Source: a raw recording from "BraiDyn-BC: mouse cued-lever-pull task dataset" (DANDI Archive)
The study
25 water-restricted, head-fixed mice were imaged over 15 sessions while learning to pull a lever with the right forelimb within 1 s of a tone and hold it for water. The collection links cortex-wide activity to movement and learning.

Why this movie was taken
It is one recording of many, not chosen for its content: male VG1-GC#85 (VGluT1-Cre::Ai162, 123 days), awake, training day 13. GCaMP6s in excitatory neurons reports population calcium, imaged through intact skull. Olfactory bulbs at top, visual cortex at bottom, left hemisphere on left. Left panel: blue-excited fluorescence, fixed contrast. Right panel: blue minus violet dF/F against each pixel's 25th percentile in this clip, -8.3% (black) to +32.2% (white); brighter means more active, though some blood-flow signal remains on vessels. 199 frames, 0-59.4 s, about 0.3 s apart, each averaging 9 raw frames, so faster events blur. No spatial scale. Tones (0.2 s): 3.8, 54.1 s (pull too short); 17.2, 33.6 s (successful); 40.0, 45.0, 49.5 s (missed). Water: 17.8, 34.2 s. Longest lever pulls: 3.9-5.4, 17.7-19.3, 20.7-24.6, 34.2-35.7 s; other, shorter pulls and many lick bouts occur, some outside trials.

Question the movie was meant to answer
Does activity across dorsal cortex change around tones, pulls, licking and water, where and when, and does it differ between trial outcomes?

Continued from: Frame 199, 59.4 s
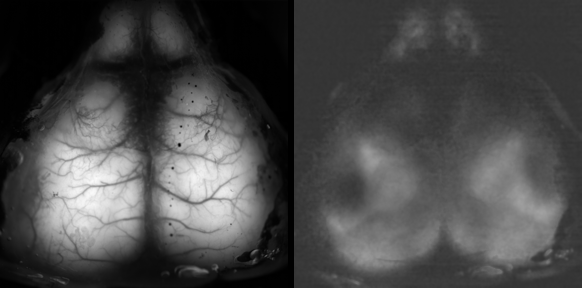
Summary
Excitatory neurons across this awake mouse's dorsal cortex switch repeatedly between linked activations and low states, and the switching follows what the mouse is doing. Limb somatosensory activity tracks recorded body movement closely (rank correlation about 0.9 over 2 s steps), much more tightly than medial frontal cortex (0.44). The clip opens with paired limb and trunk areas active (0.0 s), followed by a broad trough near 2.4 s. Most later bouts begin in frontal-motor cortex, often with presumed whisker cortex (about 3, 8, 11, 16, 23 and 28 s). Limb and trunk cortex then rises around dim barrel fields as licking or lever contact begins, before falling when they stop, as at 7.5 and 10.2 s.

Order and duration vary. The seventh bout builds in two steps, the second with licking and a pull (28.2-29.4 s). Limb cortex stays on a plateau long after the second reward (36.0-38.4 s) while movement continues. Bouts at 33.9 and 49.8 s are not frontal-led, and the last rise starts posteriorly (58.5-59.4 s). The olfactory bulbs often brighten late in bouts. Indicator decay, display saturation and residual blood-flow signal blur these transitions.

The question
The movie answers partly. Activity clearly changes around licks, pulls and body movement: bilateral limb and trunk activity accompanies or follows them inside trials (4.5-5.7, 18.0-19.2, 34.5-38.4 s) and outside (8.7-9.3, 12.6-14.1, 30-31 s). Frontal cortex rises about 0.2-1.2 s before the first lick or pull in eight bouts, but not in the trial at 33.6 s or after the tone at 49.5 s, and a frontal-whisker rise at 52.8 s has no lick or pull with it. Rises before the tones at 3.8, 17.2 and 54.1 s cannot be tone responses; rises after 33.6 and 49.5 s follow the tone, but licking begins within 0.2 s. No distinct water response is established. The anterolateral bands near 21.6 s appear without licks, so they are not explained by sensed licking. No outcome signature is clear: frontal-led rises precede both too-short and successful trials, and during all three misses the mouse licked without pulling while cortex was often strongly active (46.8, 50.4 s). Two successes, two short pulls and three misses are too few.

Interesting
First, frontal-whisker activity often leads licking, pulling and limb activity, inside and outside trials. It may reflect preparation, whisking or arousal, followed by movement feedback. I am confident of the order here, less of its cause. The same mouse at rest before training shows similar frontal-whisker states without lever pulls, so they are not specific to the task. Whisker and pupil tracking aligned to lick and pull onset could separate these causes.

Second, the olfactory bulbs often dip as cortex rises and brighten later (dark at 23.7 s, bright at 24.9-26.4 s), following limb cortex by about 0.9 s on average, with exceptions at 54.0 and 57.3 s. Sniffing tied to behavioural state is possible; blood flow could contribute. I am moderately sure of the timing, unsure of the source. Recording respiration and applying a full haemodynamic correction across sessions would test it.

Third, limb foci sometimes favour the right hemisphere, on the pulling paw's own side (34.2-35.1, 54.6 s), starting before lever contact at 33.9 s. The same mouse tends to the right on training day 12, while another trained mouse shows no consistent side. Left-paw bracing could explain this. I am confident of the asymmetry, unsure of its meaning. Tracking both paws, mapping paw areas and adding force sensors could separate bracing from ipsilateral pull-related activity.

